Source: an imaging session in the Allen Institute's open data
# A motor cortex cell that earned 117 rewards with almost no visible bursts

For 25 minutes, the light from one cell in a mouse's motor cortex controlled a water spout. The session looks like a success. The mouse won 117 of 136 trials. The spout's travel time fell from 5.6 to 2.2 seconds even as the task was made harder, before climbing to about 8 seconds at the hardest setting. Yet the controlling cell gave just one clear flash of the kind that can mark a burst of spikes, and it did not respond to the start cue. Its background glow wandered up and down over minutes, and the mouse's fortunes followed.

With so little visible firing, other processes in the cortex stand out. Bouts of licking moved the brain by about 3 µm on average. About two seconds later, nearly half the cells dimmed together, with a timing that suggests widening arteries. The controlling cell supplied noise, slow drift, movement and perhaps blood flow to the interface, and little that can be identified as a learned command.

## The circuit and the task

Layer 2/3 of motor cortex is a recurrent network that combines sensory and long-range input and passes it to the output neurons below. Other work shows that it can be retrained within minutes. When one "conditioned" neuron controls a reward spout, that neuron typically raises its activity more than its neighbours over tens of trials. It fires in bursts, so most of the spout's travel comes in the last second before reward (Daie and colleagues, 2026, bioRxiv preprint).

Here, 24 hand-picked cells were imaged 58 times a second, 120 µm deep in primary motor cortex, probably near the top of layer 2/3. The mouse was a head-fixed, water-restricted female aged six and a half months. She carried a Cre-dependent Cas9 gene, but the records name no gene edit, indicator, cell type or training history. I assume the cells are neurons carrying a calcium indicator. Their signals include light from the surrounding tissue.

Three minutes of rest preceded the task. On each trial a sound cue opened a ten-second window. Whenever the conditioned cell's brightness exceeded a fixed threshold, the spout advanced in proportion to the excess. After 7 mm of travel, a lick released water. The total excess light required was raised in five steps, ending at 7.1 times its starting value. The spout's command signal followed this cell and no other, although it often froze for about a fifth of a second.

## What moved the spout

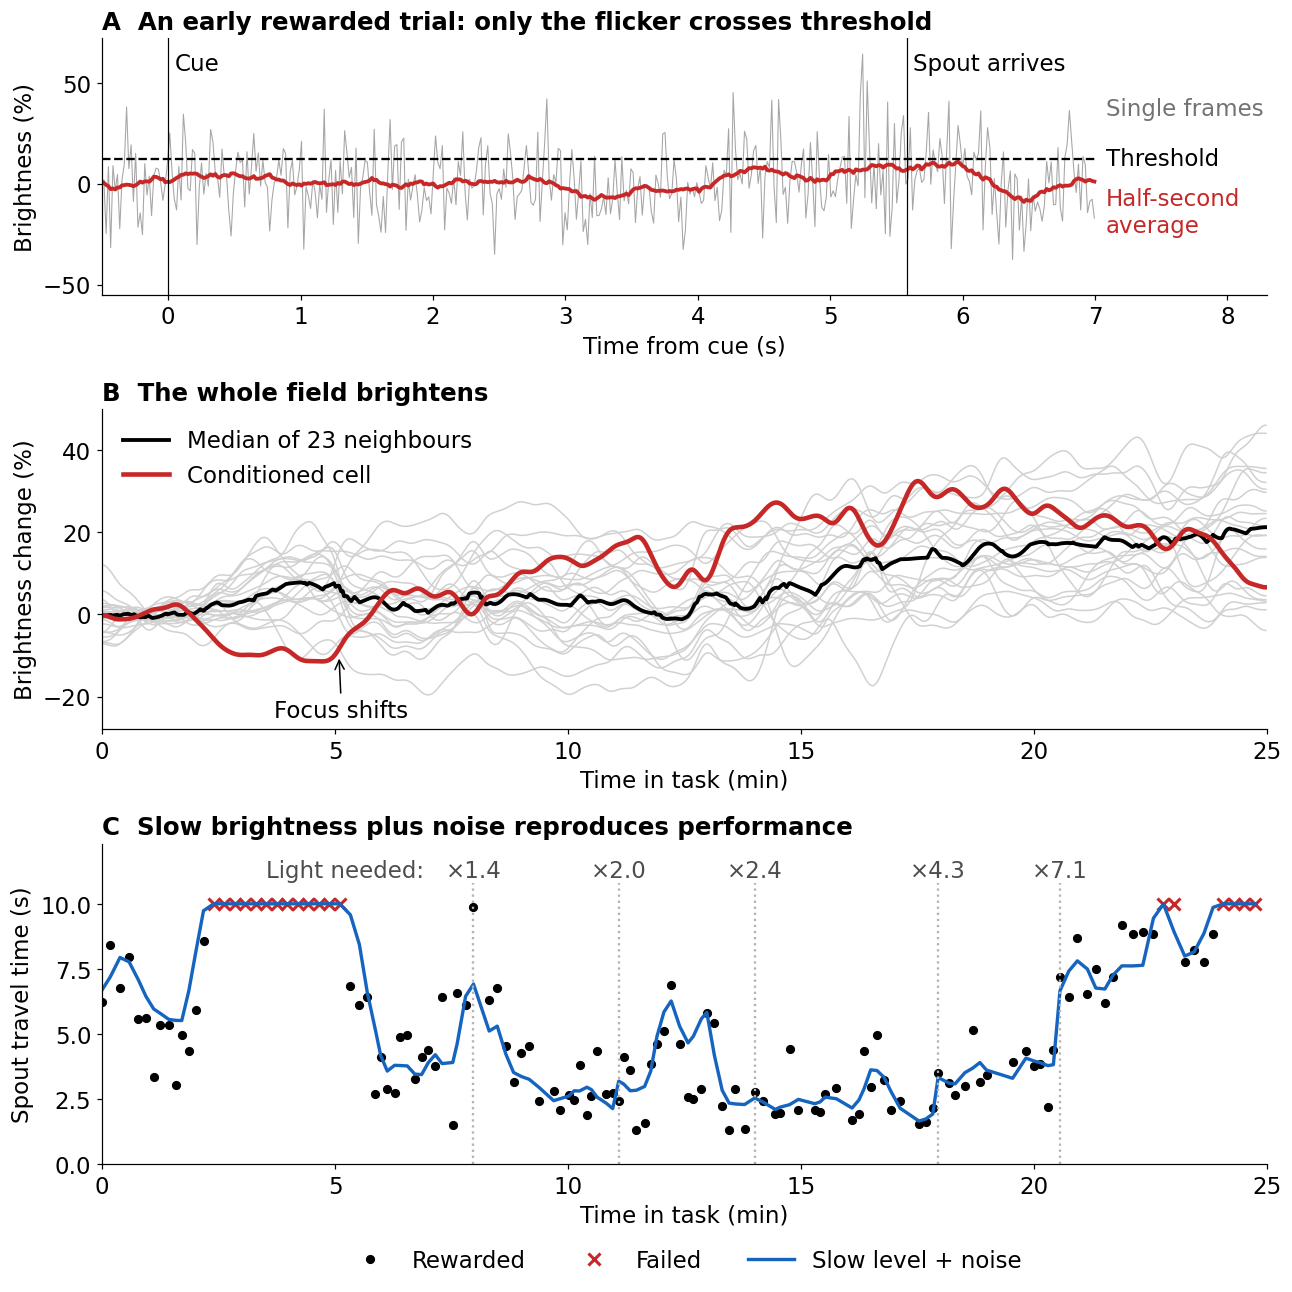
**1. The conditioned cell drove the spout with a steady glow and random flicker.** At the start, the threshold lay 12% above the cell's mean brightness, while its light fluctuated by about 16% from frame to frame. It therefore crossed threshold on 22% of frames without any sustained rise (panel A). As each cell brightened, its flicker grew as the square root of brightness, as expected from the random arrival of photons.

The interface added up every upward crossing and ignored the downward ones, which turned noise into forward motion. Had the cell's light been averaged over just a quarter of a second, none of the 31 rewards in the first 44 trials would have been won. Later the glow itself rose above threshold, and the averaged signal would still have won about 65 of the last 92 trials.

An imitation cell, built from the real cell's 30-second average brightness plus random noise, does almost exactly as well as the real one (panel C). It wins 116 trials, with a range of 114 to 118, and matches the outcome of 133 of the 136. Its travel times correlate with the real ones at 0.93, or 0.89 if it uses only the brightness before each cue. Real trials were only 0.2 seconds faster, an unreliable difference. Precise timing of activity within a trial thus added little.

The cell also lacked the usual marks of control. In the second after the cue, it differed from its running level by −0.2 ± 0.4% (mean and standard error). The final second of travel, when licking usually began, covered 27% of the distance, a reliable but small excess over the 23% expected at constant speed.

**2. The cell's slow rise was large, but its neighbours rose too.** Between minutes 17 and 20, the conditioned cell was 28% brighter than in the opening trials (panel B). This mattered: had it stayed at its opening level, it would have won about 21 of the last 92 trials instead of 86.

Some evidence favours a learned, sustained increase in firing. The cell rose earlier than most, and between minutes 13 and 17 it was one of three leaders, up 23% against a median of 6% for its neighbours.

More evidence points elsewhere. By minutes 17 to 20, the median neighbour had gained 14%, and three had gained more than the conditioned cell. In the last minute it ranked 18th of 24, up 9% against the neighbours' 20%. Half of its peak rise merely restored the brightness it had shown at rest before the task. Measured from rest, it gained 12% and the median cell 13%. Given the same starting level and noise, the neighbours' slow changes would have earned a median of 97 rewards, and five would have beaten the real score.

The cause of the shared brightening is unknown. Bleaching would dim the cells, so it is not the explanation. A gradual change in focus, blood volume or resting calcium could each contribute. A learned component on top of that drift remains possible.

**3. Runs of success and failure came from the cell's slow level.** A success followed 114 of 117 successes, but only 2 of 18 failures. Consecutive travel times correlated at 0.63. This resembles a memory of the previous trial, but the correlation fell to −0.07 once slow brightness and task difficulty were allowed for.

The longest run of failures shows how little it took. About two minutes in, the conditioned cell faded by 10% while 20 of its 23 neighbours brightened. The mouse failed 13 trials in a row. The fading began while she was still being rewarded, and with no measured change in depth. Only in the run's last minute did the tissue drift out of focus. Then, at five minutes, the focal plane jumped back by about 14 µm, probably through refocusing. The cell brightened by 9%. The next trial nearly succeeded, and the following 99 all did. What looks like a breakthrough began with a change of focus. Failures returned at the hardest setting, where the cell was fading again and lost 6 of 21 trials.

Brightness also had a cost. After each reward, the cell's signal had to stay low for 0.2 seconds before another trial could start. As the cell brightened, the median extra wait grew from 1.1 to 4.0 seconds, and once reached 27 seconds. The fastest stretch of trials therefore paid 5.3 rewards a minute, less than the 5.8 of the opening trials or the 6.5 reached in mid-session. A cell that bursts on cue and then falls quiet would escape this penalty. This one stayed bright between trials.

## What licking did to the field

The mouse was engaged. On 104 of 117 rewarded trials her tongue met the spout before it had finished its approach, typically with 0.85 mm still to go. She then licked about 16 times over 2.6 seconds. Of the 24 cells, 22 changed reliably around these bouts, compared with randomly shifted bout times. The changes came in two waves.

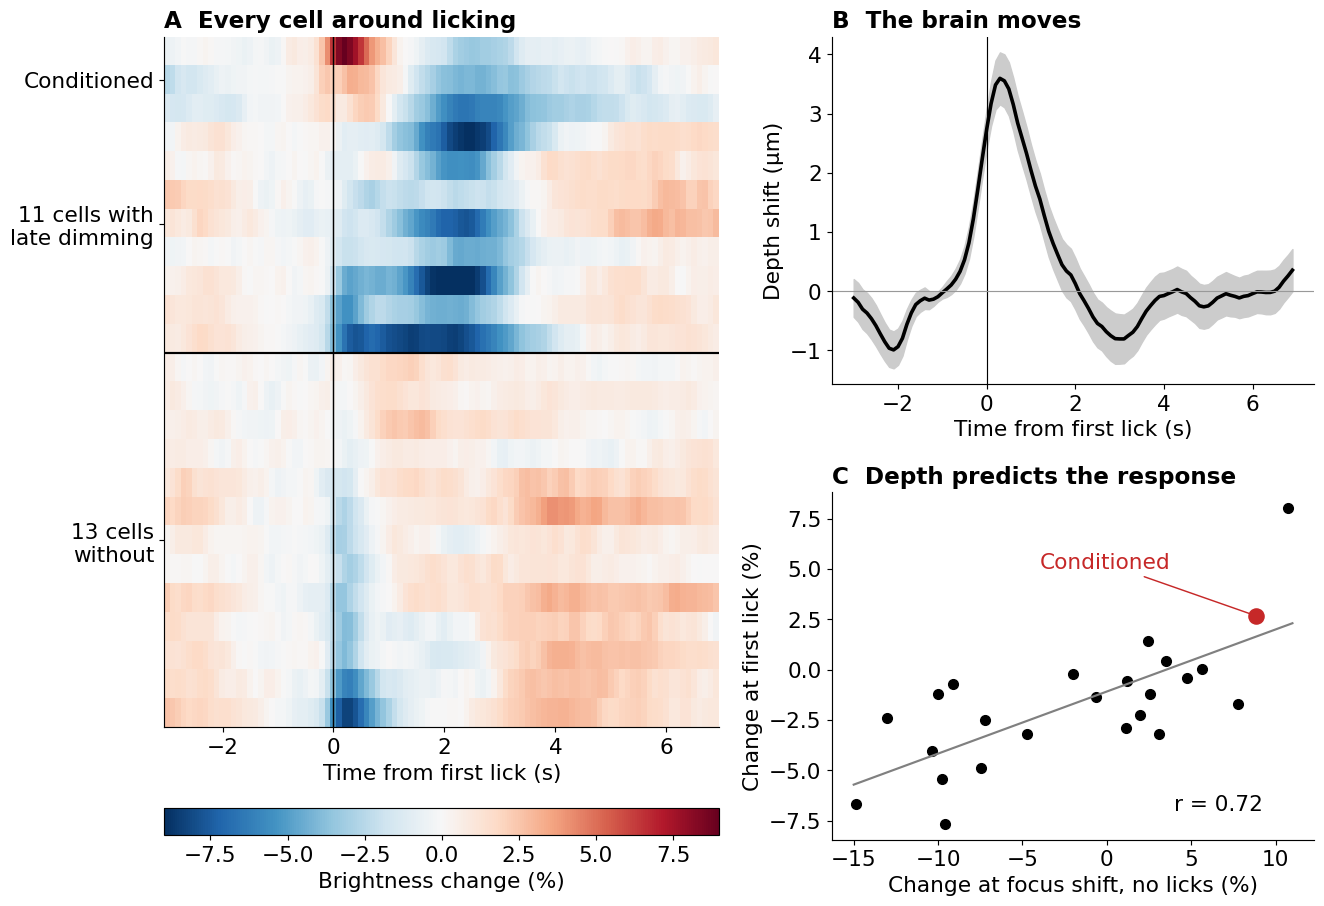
**4. The first wave had the pattern of a brain movement.** Within 0.6 seconds of the first lick, 13 cells dimmed, by up to 8%, and two brightened (panel A). One of the two was the conditioned cell, which gained 2.7%. Taken alone, this could be read as a motor command with suppression of the surrounding cells.

At the same moment, however, the tissue shifted in depth by 3.3 ± 0.4 µm (panel B). A thin optical section catches each cell at a different height, so one displacement brings some cells into focus and takes others out. Licking is a known cause of such brain movement (Ryan and colleagues, 2020, Journal of Physiology).

The focus shift at five minutes provides a separate test, because it came with no water and the spout out of reach. Cells that brightened then tended to brighten at the first lick, and cells that dimmed tended to dim (correlation 0.72, panel C). The sizes agree too. Lick responses were about 0.3 times as large as responses to the 14 µm shift, which implies a movement of roughly 4 µm. Depth fluctuations between bouts predicted the pattern better still, at 0.86.

The evidence is not uniform. The small depth changes during the initial rest did not predict the pattern reliably (0.31). Bouts with the least measured movement still showed the wave at about four-fifths strength, so either single depth readings are too noisy or part of the wave has another source.

Water was unnecessary. In 23 bouts at an empty spout, the cells showed nearly the same pattern (0.89), and the conditioned cell brightened by 5.8%. Its response during rewarded bouts hardly changed with practice, measuring 2.4%, 2.8% and 2.8% in successive thirds. Some lick-related firing may be mixed in, but these values are close to the 2% that its response to the focus shift predicts.

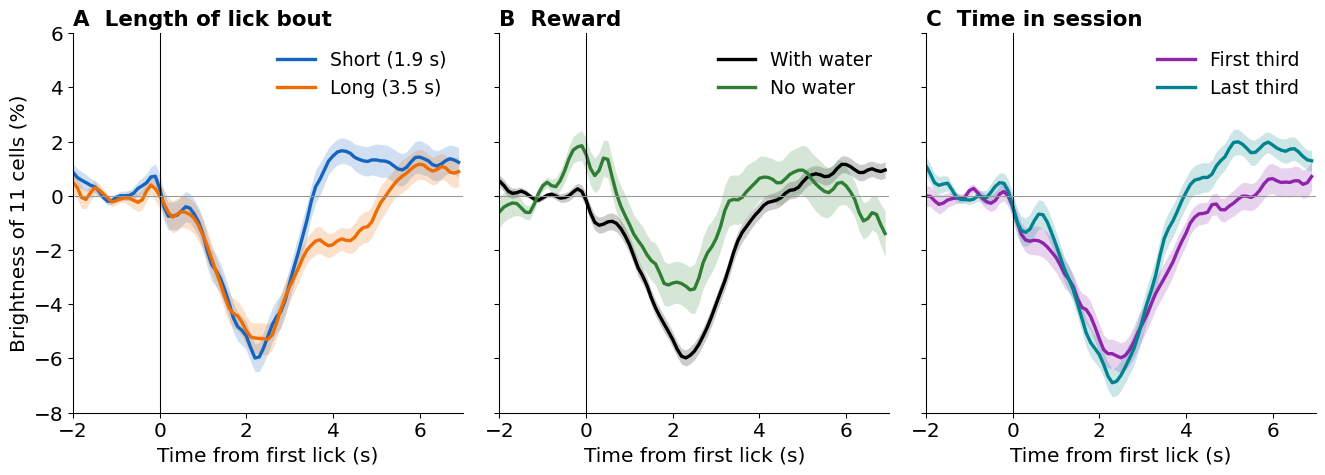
**5. A second wave dimmed eleven cells on a nearly fixed schedule.** About two seconds after the first lick, eleven cells lost between 2% and 9.5% of their light, 5.5% on average. The other thirteen stayed within about 1.5% of baseline. The dimming reached half depth at 1.4 seconds, was deepest at 2.3 seconds and had half recovered by 3.3 seconds. It appeared in 107 of 114 bouts, and alternate bouts picked out nearly the same cells.

This wave was separate from the first. The brain had returned to its earlier depth (−0.2 ± 0.4 µm), and a cell's sensitivity to depth did not predict its late dimming (correlation 0.11). Nor did the sign or size of its first response (0.01). Bouts with no detectable sideways movement dimmed the cells about as much. The conditioned cell was among the eleven, losing 3.9%.

The start of licking set the timing. Bouts lasting 1.9 and 3.5 seconds produced almost the same dimming, about 5%, with troughs at 2.2 and 2.5 seconds (panel A). In long bouts the cells began recovering while the mouse was still licking, although a shallow tail remained. Licking an empty spout gave a smaller dimming of 3.2% (panel B), spread less selectively across the cells. Reward may add to the wave, but these bouts were also shorter and came within seconds of a rewarded one.

The wave did not adapt over the session, measuring 5.6%, 4.7% and 6.3% in successive thirds (panel C). It was weaker when bouts came 6 seconds apart than when they came 12 seconds apart, 4.7% against 6.3%. But closely spaced bouts were concentrated in one part of the session, and allowing for that removed the effect. There is no firm evidence that one wave weakens the next.

My best guess is that these cells lie in the shadow of arteries. In awake mice, even brief movements dilate cortical arteries, which reach their widest within a few seconds under local neural control (Zhang and colleagues, 2022, Neurophotonics). Blood absorbs light, and vascular changes can give cells apparent responses even when they carry a fluorescent protein that does not sense calcium (Yogesh and colleagues, 2025, eLife). This would explain the delay, the fixed shape and the sparing of about half the cells.

No vessel was measured here, however. Delayed inhibition of steadily firing cells, or of the fibres around them, could also dim the field. Cells beneath a shared artery might also fluctuate together at rest, and the eleven did so only slightly more than a random group.

## What the cells did on their own

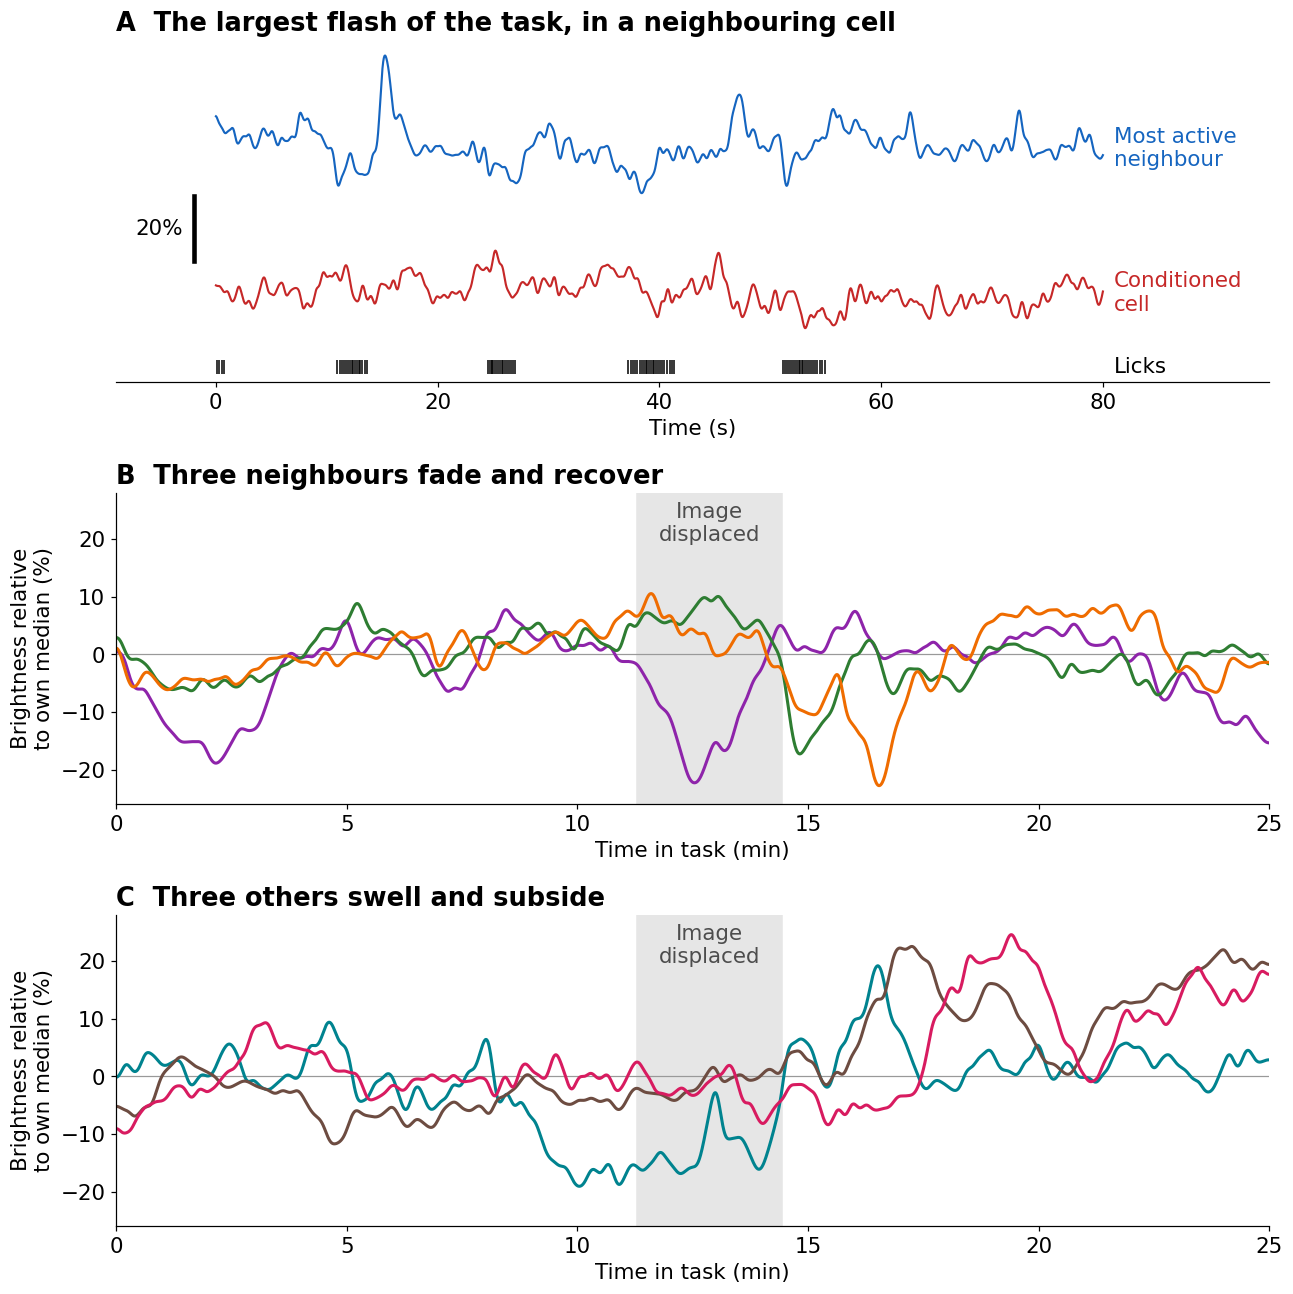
**6. Brief flashes were rare and showed little preference for the task.** The field did contain signs of firing. By a strict count, twenty cells produced a total of 72 flashes, meaning rises confined to one cell and exceeding four times its usual fluctuation. Only eight downward events were as large, so most flashes were not noise. A typical flash raised brightness by 17% and lasted about 0.7 seconds. The largest reached 30% (panel A). Some probably reflect calcium entering during bursts of spikes, although the average flash rose as slowly as it fell, without the sharp onset and long tail typical of such signals.

The most active cell gave ten flashes in 25 minutes, and the runner-up nine. The conditioned cell gave one, and none at rest.

Across the field, flashes occurred about three times a minute during the task and about six times a minute in the short rest. Thirty-three fell during the spout's approach, against about 31 expected by chance. Just under a third fell in the three seconds after a first lick, at most a modest excess over chance. Away from the aftermath of licking, only one cell changed reliably in the second after the cue.

This does not show that motor cortex was idle. With signals this noisy, single spikes and modest steady firing would be invisible. Weak indicator responses or bright background light could make an ordinary circuit look this quiet.

**7. Most cells wandered up and down for minutes at a time.** Beyond the shared brightening and their own steady trends, 19 of the 24 cells strayed by more than 10% at some point. Three neighbours sank 17% to 23% below their usual brightness and then recovered, spending roughly 60 to 85 seconds beyond half depth (panel B). Their deepest points fell near minutes 12.5, 15 and 16.5. Three others swelled by 19% to 25% for about one to two minutes and then subsided (panel C).

These swings were as large as a typical flash and lasted about a hundred times longer. A change in laser power would have affected all cells together. The image was displaced sideways from about minute 11 to minute 14. One fade fell within that stretch and the other two began around its end, so local optical causes are plausible. A slow change in a cell's resting calcium is also possible. Whatever their origin, the swings show that cells with no control over reward could wander further than the 10% that cost the conditioned cell 13 trials.

## What this session shows

In this one mouse, light from a small patch of upper motor cortex changed on three timescales. Individual cells flashed for under a second. Licking was accompanied by a depth shift and then a delayed dimming, together lasting about four seconds. Over minutes, cells drifted by tens of percent, partly together and partly alone. The slowest process, together with photon noise and the difficulty setting, decided almost every trial.

This does not contradict the rapid single-neuron learning found in other work. It suggests a reason why such learning might fail to appear. If the spout arrives whether or not the cell bursts, the circuit receives little information about which activity deserves reinforcement. That explanation is a guess. The measured result is that faster trials in mid-session, continued rewards as the task grew harder and a rise in the conditioned cell at reward all occurred with no detectable growth in cue-driven or lick-driven activity in that cell.

